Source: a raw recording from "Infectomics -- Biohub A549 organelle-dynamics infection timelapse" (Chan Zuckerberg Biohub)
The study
Live human A549 lung adenocarcinoma cells carrying a fluorescent organelle reporter are filmed over time on Mantis, a combined label-free and light-sheet microscope, uninfected or infected with Zika or dengue virus. The collection records organelle dynamics during infection.

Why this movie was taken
It is one of 12 dengue fields (MOI 5; wells B2 and C4) with this marker, compared with 12 uninfected fields; this one is from well C4. Nobody chose it for what it shows. Top: fluorescence, green = SEC61B (endoplasmic reticulum), magenta = mCherry viral infection sensor. Not stated in the record, from general knowledge: such sensors are anchored in the endoplasmic reticulum, and cutting by the viral protease lets them move into the nucleus. Bottom: label-free phase of the same field, one plane. 50 frames, 26.6 min apart, from 3.5 to 25.24 h after infection (taking the archive's 'hours post perturbation' as the first frame); 0.182 µm per pixel. Frame 40 is empty in the archive and shown black. Fluorescence is a projection that may not span the cells' whole depth, with fixed contrast and gamma 0.7; the brightest parts can saturate. Bleaching, drift and focus are uncorrected. Fields of one well can overlap.

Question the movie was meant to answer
Do the distribution and brightness of the sensor and the endoplasmic reticulum marker, and the cells' shape and state, change over this period, and if so when and in which cells?

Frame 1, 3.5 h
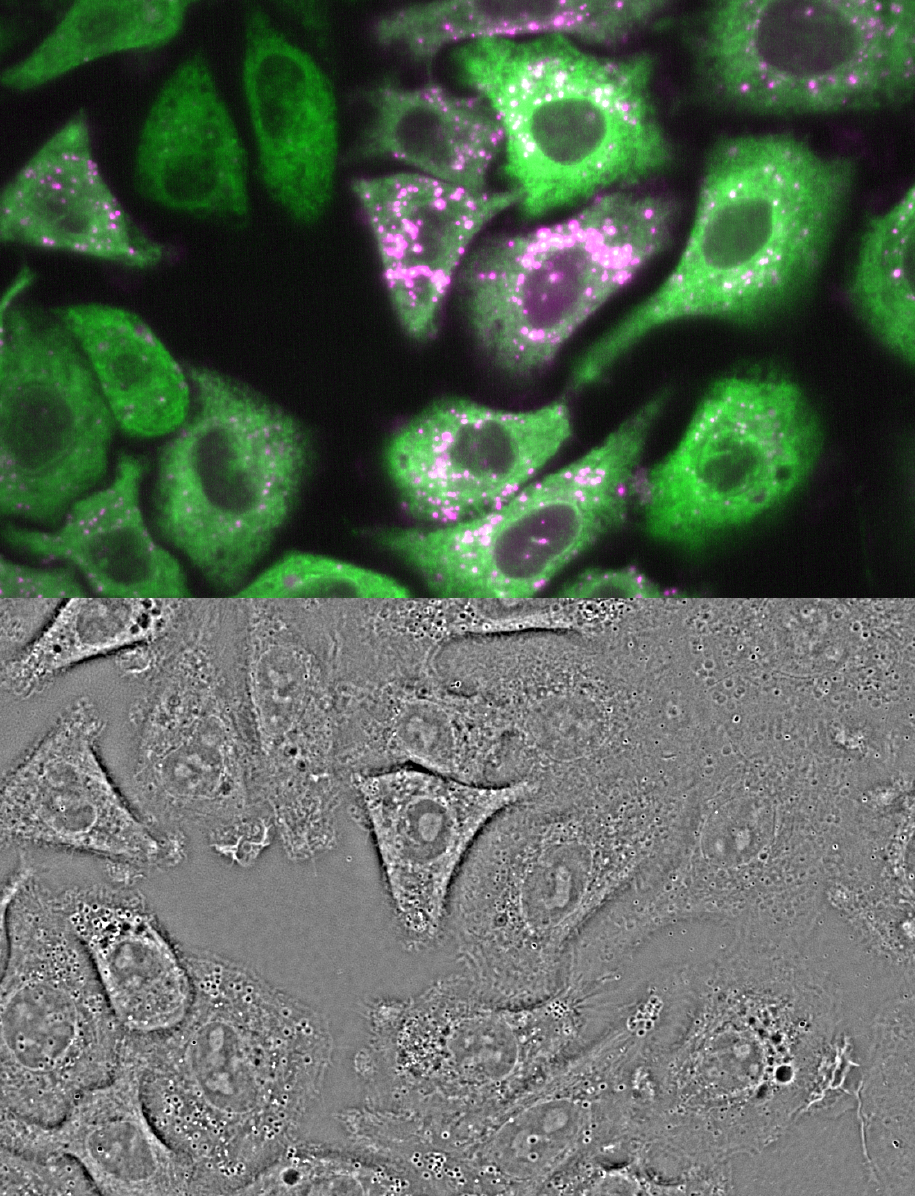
These A549 cells, derived from lung epithelium, carry SEC61B, a subunit of the translocon through which new secretory and membrane proteins enter the endoplasmic reticulum. Dengue virus depends on this organelle: from other work, its RNA is translated there into a polyprotein, the NS2B-NS3 protease helps cut it, and the membrane is remodelled into replication compartments. If the sensor is of the usual ER-anchored type, that protease should free mCherry to enter the nucleus, so the experiment can follow viral activity alongside ER organisation and cell health.

At 3.5 h the cells look healthy: they are spread and attached with gaps between them, and phase shows intact nuclei with prominent nucleoli. The ER fills the cytoplasm and spares the nucleus, with SEC61B levels differing widely between cells. The sensor also varies, and sits mostly in cytoplasmic puncta, often clustered beside the nucleus; these are probably lysosomes or aggregates, since mCherry resists degradation. Most nuclei are sensor-poor, but two, in the central cell and an elongated cell below it, hold a faint haze with small spots. This early, that could be leaky or excess reporter as easily as cleavage, so only a later rise in nuclear signal would argue for infection.

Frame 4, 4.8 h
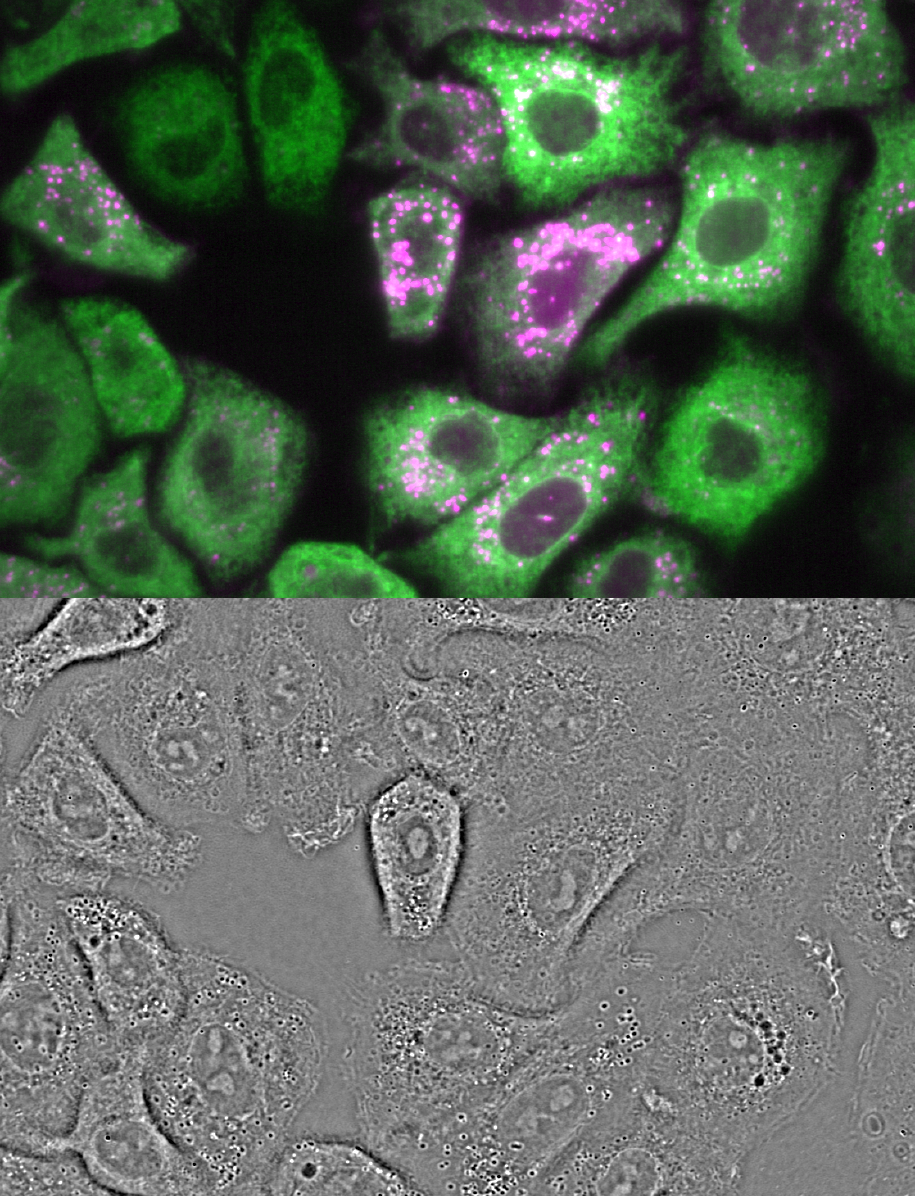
The cells are mostly migrating and reshaping, with no clear sign yet of viral protease activity. The triangular, sensor-rich cell stays anchored to its neighbour by a pointed corner until 4.4 h, then lets go and by 4.8 h has shortened into a compact body with a strong phase edge, so it is probably thicker. Loss of adhesion under actomyosin tension would explain so quick a recoil. Its nucleus and nucleolus stay intact, so this looks like retraction, not death. Meanwhile the elongated cell below broadens its narrow upper end and the vacuole-bearing cell beside it spreads, their ER extending out as a ragged fringe, so the field is not contracting as a whole.

The sensor puncta shift within the cytoplasm, as motile organelles would, and gather more tightly beside the central cell's nucleus. The nuclear haze and spots persist in the same two cells without a convincing rise, which favours a pre-existing reporter difference over new cleavage. SEC61B keeps its normal distribution.

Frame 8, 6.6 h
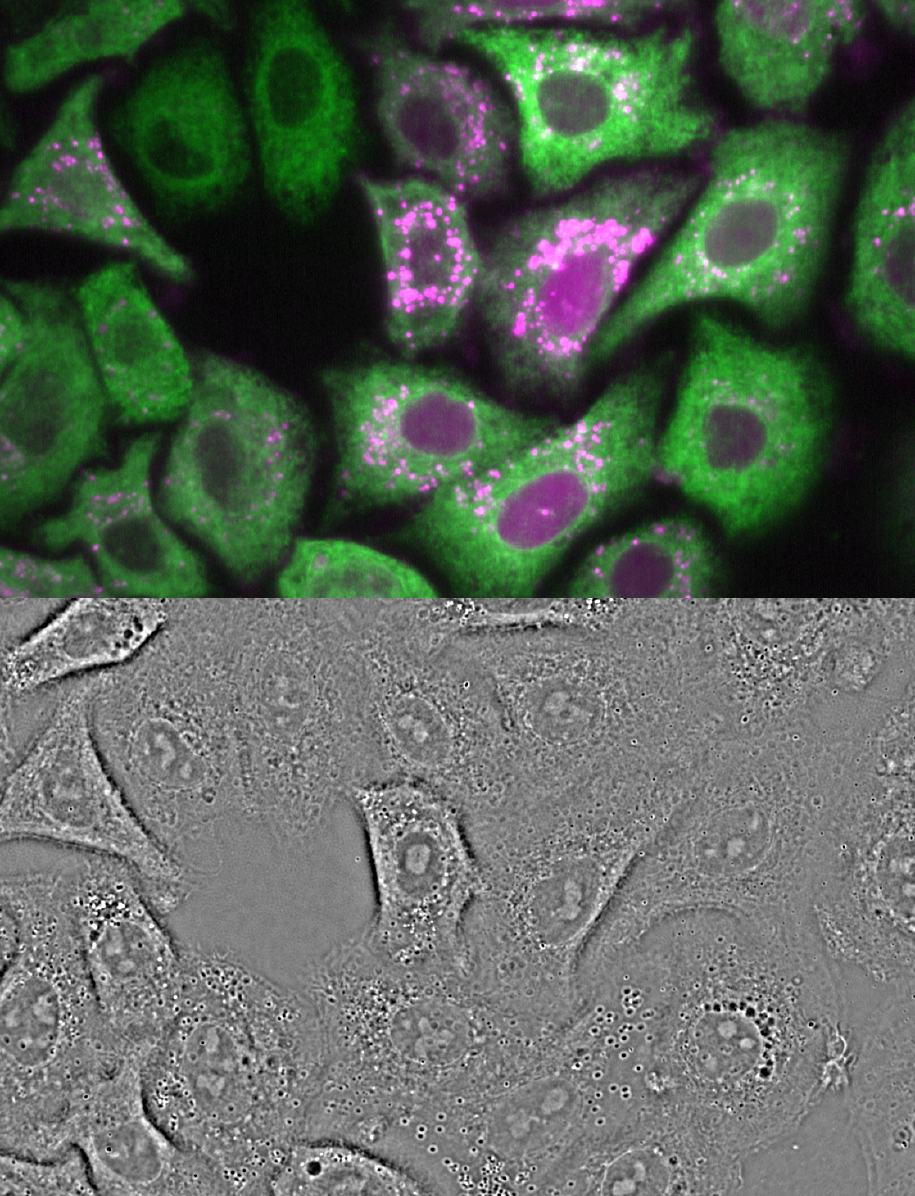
The sensor is now accumulating in the nuclei of a cluster of neighbouring cells, the first change here that fits dengue protease activity. The haze deepens gradually from about 5.3 h, most clearly in the central and elongated cells. The cell beside the elongated one, whose nucleus was dim at 4.8 h, joins them by 5.7 to 6.6 h, and the vacuole-bearing cell's nucleus gains a fainter haze. Cells farther away stay sensor-poor in the nucleus, which argues against a field-wide imaging drift. Probably newly made NS2B-NS3 is freeing mCherry from the ER: uninfected cells of the same experiment, carrying the same sensor, keep dark nuclei over these hours, so rising reporter expression alone is a weaker explanation. In other cells with an ER-anchored sensor of this kind, nuclear entry began about 8 h after dengue infection (PMC9640912), so the onset here is early but of the same order.

Protease activity would precede visible ER damage: SEC61B still fills the cytoplasm normally, and nuclei and nucleoli look intact. The compact cell spreads again from its lower end by 5.3 h and flattens at its edges, confirming that it had retracted rather than begun dying.

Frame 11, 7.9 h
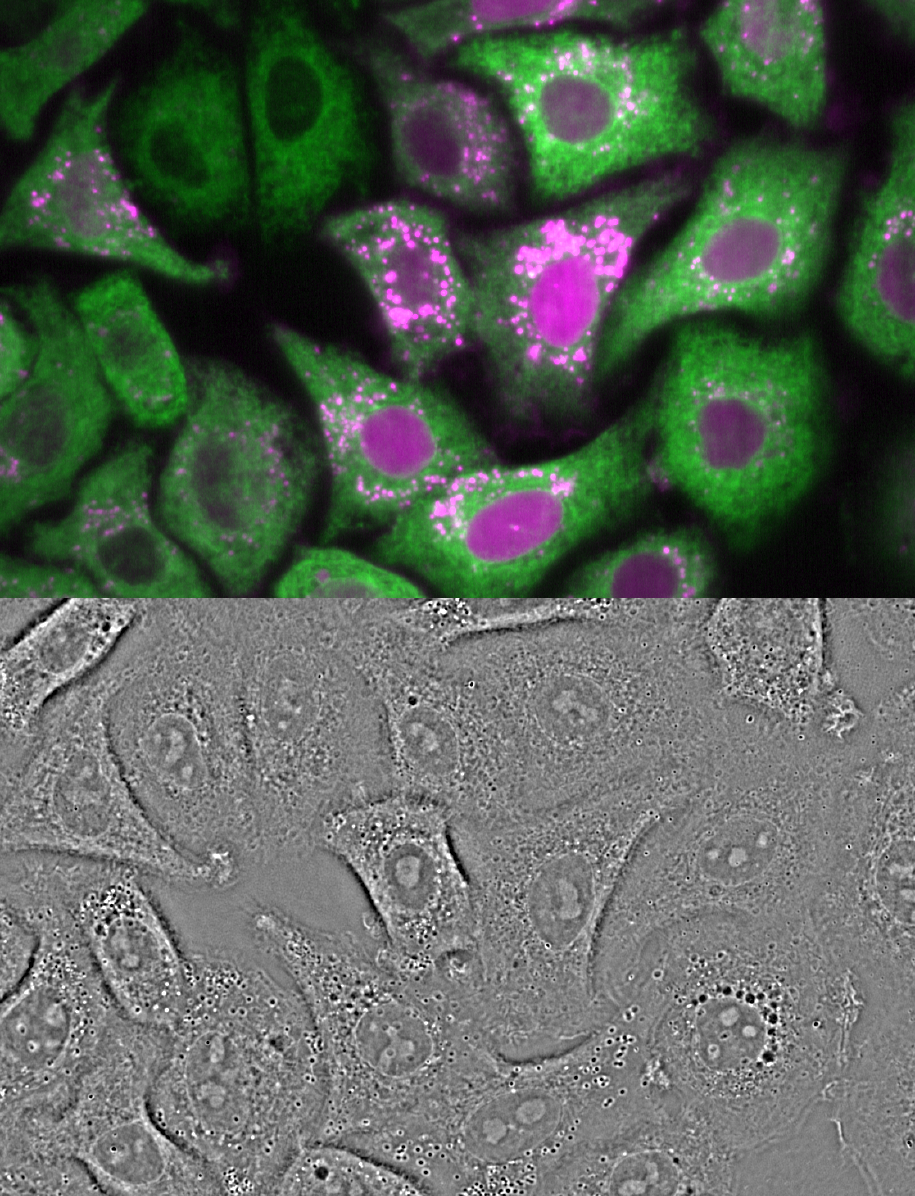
More cells are now building up nuclear sensor, and the rise accelerates in those already affected, as expected if dengue protease keeps freeing mCherry while viral translation grows. The central cell climbs most steeply from 7.0 h, and by 7.9 h its nucleus nearly matches its puncta. The elongated cell and its left neighbour also deepen, while the vacuole-bearing cell, the one to its lower left and the SEC61B-bright upper cell gain weaker haze, so the response is less confined to one cluster than I said. Staggered onset probably reflects differing viral dose or reporter level, since dengue generally needs longer to release progeny.

The compact cell is informative: despite abundant puncta its nucleus stays dim, so nuclear signal does not simply follow sensor load. The central cell's puncta persist, so they are not obviously its source.

SEC61B still fills the cytoplasm and nucleoli stay intact. Responding cells keep moving: the left neighbour extends a pointed protrusion into open space, while the elongated cell's upper border draws inward, opening a gap below the central cell.

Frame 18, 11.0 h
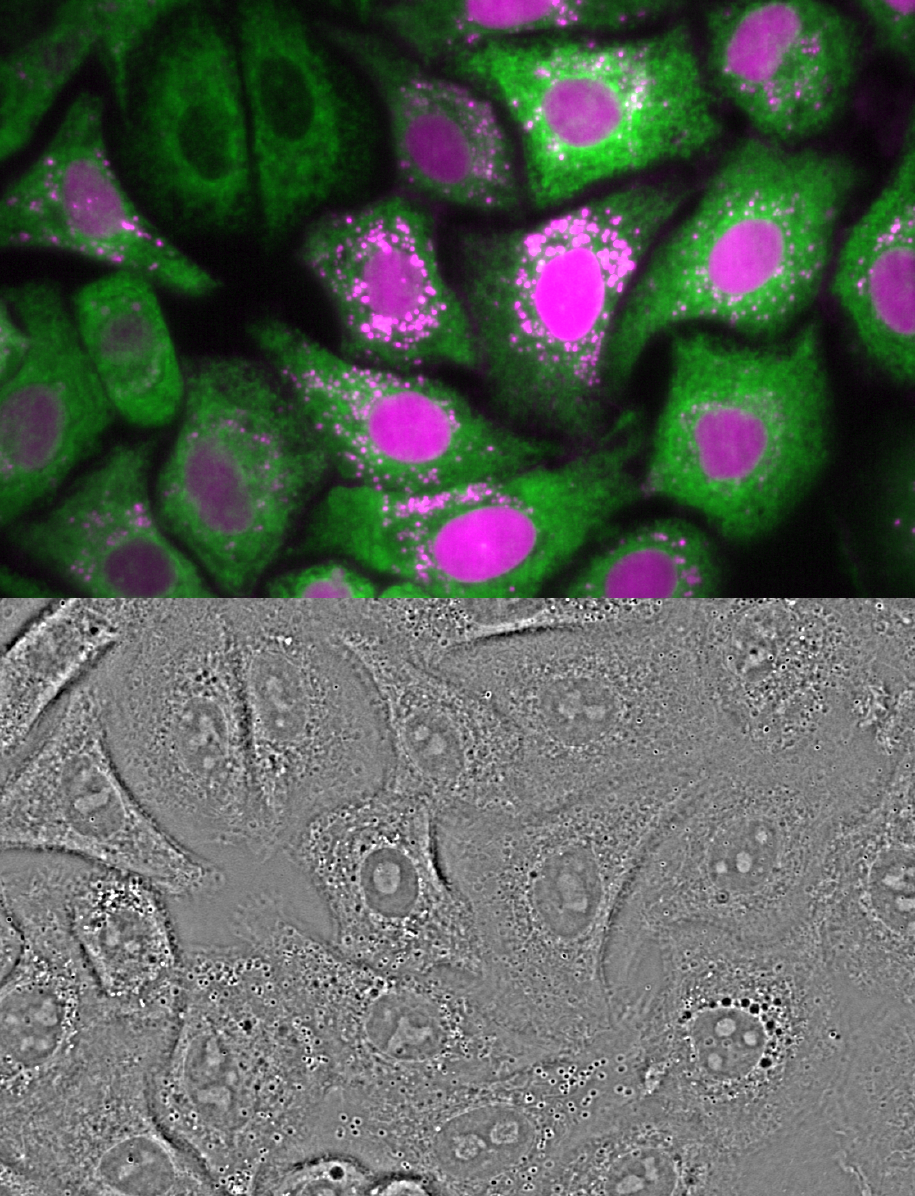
Nuclear sensor now builds up in nearly every cell that carries appreciable reporter, as expected if viral protease is active across a heavily dosed (MOI 5) population. The central cell's nucleus reaches display saturation by about 8.8 h, so its later rise cannot be judged, while the elongated cell, its left neighbour and the vacuole-bearing cell keep deepening. The compact cell's haze grows from about 8.8 h and is plain by 9.7 h, so its dim nucleus reflected a delay rather than exemption. The two abutting, sensor-poor cells stay dark, arguing against a uniform imaging change, but with so little reporter they cannot be called uninfected. In uninfected cells with this sensor the nuclei remain darker than the cytoplasm over the same hours, so reporter expression or slow leakage alone is unlikely to produce so broad a rise.

The cell at the upper right probably divides. It is round by 8.4 h with no nuclear outline, regains a small sensor-filled nucleus by 9.3 h and re-spreads from 9.7 h. At 8.8 to 9.3 h a thin bridge ties it to something beyond the field, as an intercellular bridge to a sister would. Elsewhere SEC61B still fills the cytoplasm and nucleoli stay intact, so protease activity has not visibly cost these cells their ER or adhesion.

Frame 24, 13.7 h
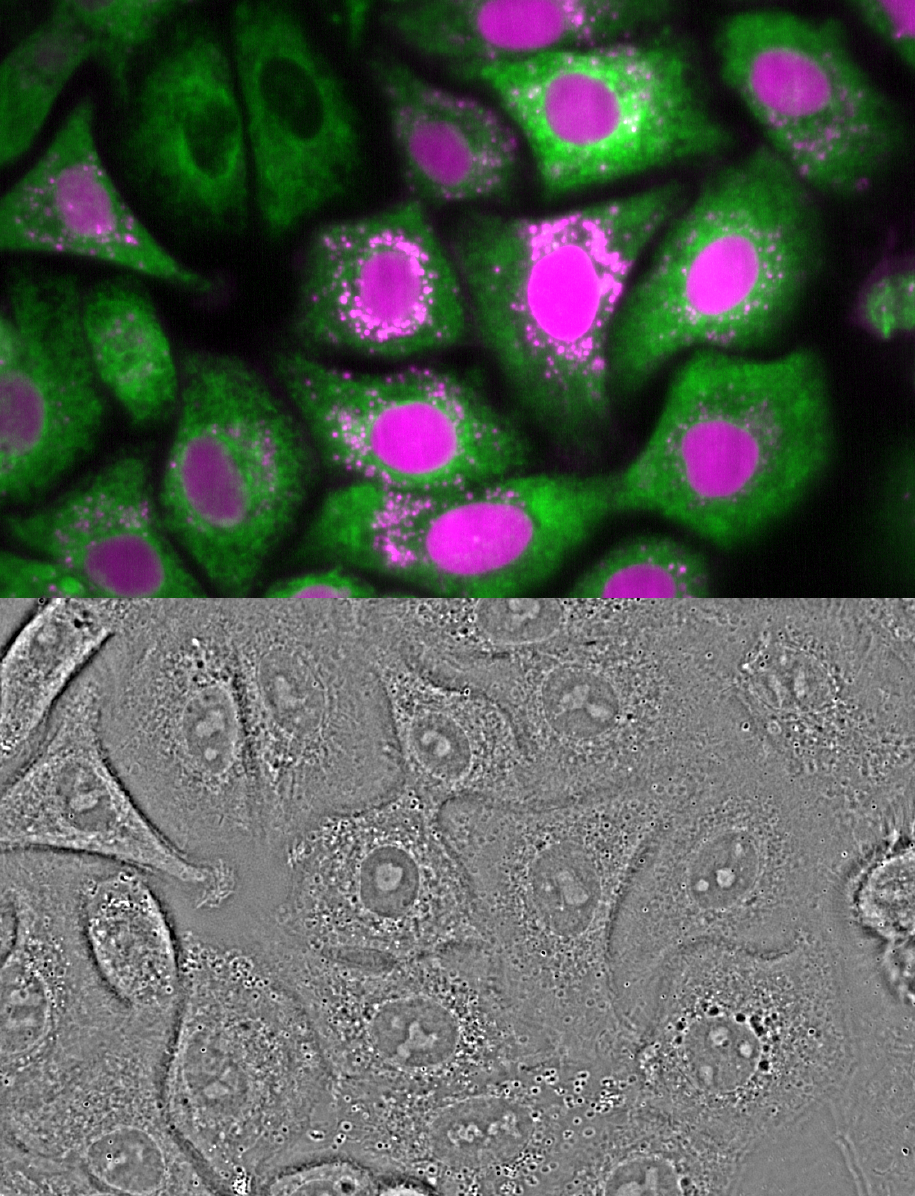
Nuclear sensor keeps building up in most reporter-bearing cells, but it has levelled off in the elongated cell since about 11.5 h and in its left neighbour since about 12.4 h. The bright right-hand neighbour is now climbing most clearly, with parts of its nucleus reaching display saturation by 13.7 h, and weaker cells at the left and lower left also deepen. Staggered plateaus suggest that each cell uses up its releasable sensor, or balances release against loss, on its own schedule.

The affected cells hold their ER and shape, with one exception. The cell at the right edge, spread with a sensor-filled nucleus until 12.8 h, is round by 13.3 h: SEC61B surrounds a patchy dark interior, the sensor no longer concentrates in a nucleus, and retraction fibres radiate from the cell. That fits mitotic rounding, with nuclear envelope breakdown letting free mCherry disperse. By 13.7 h the visible part is smaller and lumpy in phase, which could be cytokinesis or early blebbing death; the edge hides the rest, so the outcome is open.

The elongated cell's left neighbour pulls in its long right-hand tail, and the vacuole-bearing cell extends a corner to meet the elongated cell, so motility persists. The upper-right cell that rounded earlier is now fully spread with one smooth nucleus. The abutting sensor-poor pair stays dark.

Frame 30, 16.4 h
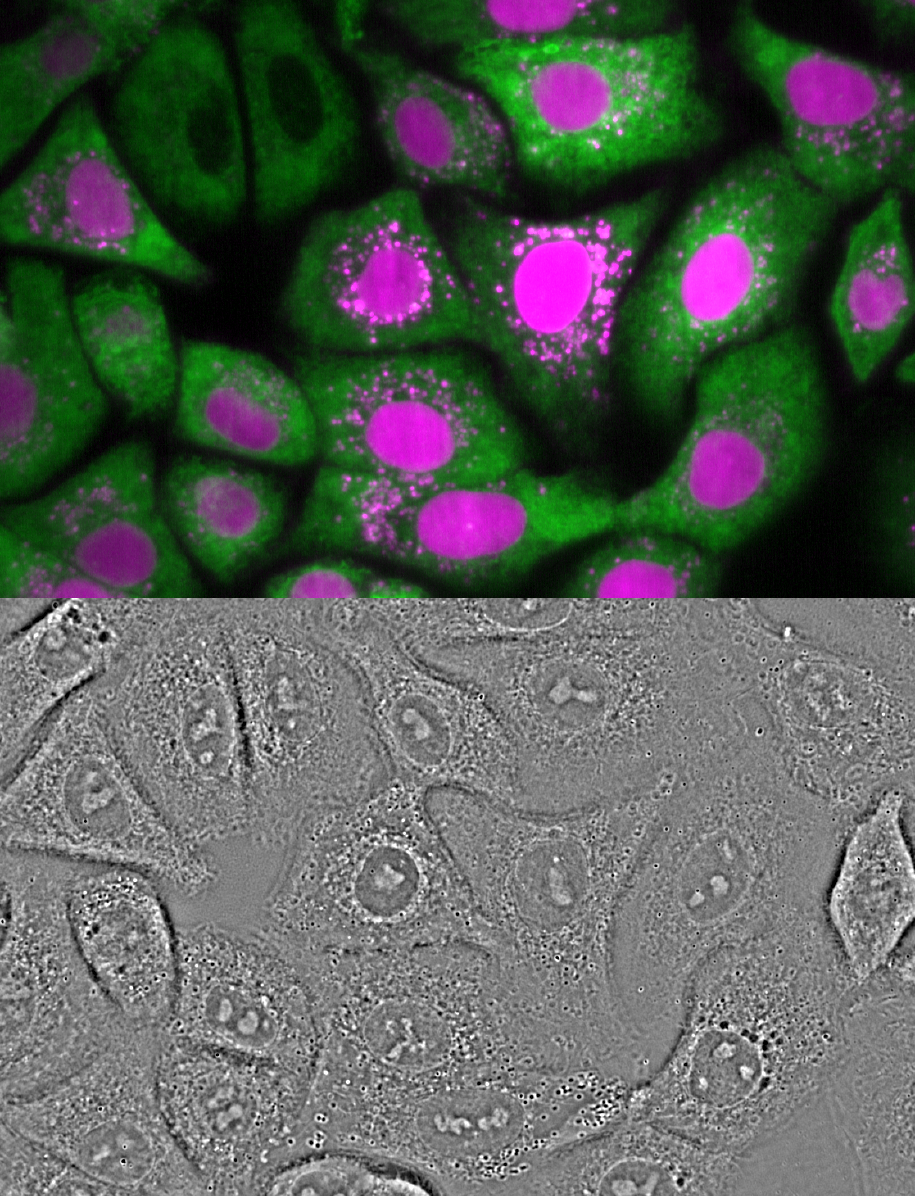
A sensor-positive cell at the left of the cluster completes mitosis, so whatever is driving mCherry into nuclei has not stopped this cell from cycling. It is spread at 13.7 h, round by 14.1 h and split into two by 14.6 h. When round, it loses its nuclear sensor and ER surrounds an irregular dark centre, as expected once the envelope breaks down and chromosomes exclude membrane. Both daughters regain nuclear sensor from 14.6 to 15.5 h, unequally at first, and flatten. So quick a return probably reflects re-import of mCherry already freed, not new cleavage.

The right-edge cell has also come through its rounding alive: by 14.1 h it has re-spread, with one sensor-filled nucleus and intact ER, and a second SEC61B-bearing body stays pressed against its lower side at the edge. That body may be its sister, so mitotic exit is likely, though cleavage itself was not seen.

The bright right-hand neighbour keeps gaining until its nucleus saturates the display by about 15.0 h. In the other strongly labelled cells, including the compact cell and the triangular cell at the left, nuclear sensor has reached a plateau or begun to slip back, so release no longer outpaces loss, dilution or bleaching. The sensor-poor pair stays dark, and SEC61B shows no collapse.

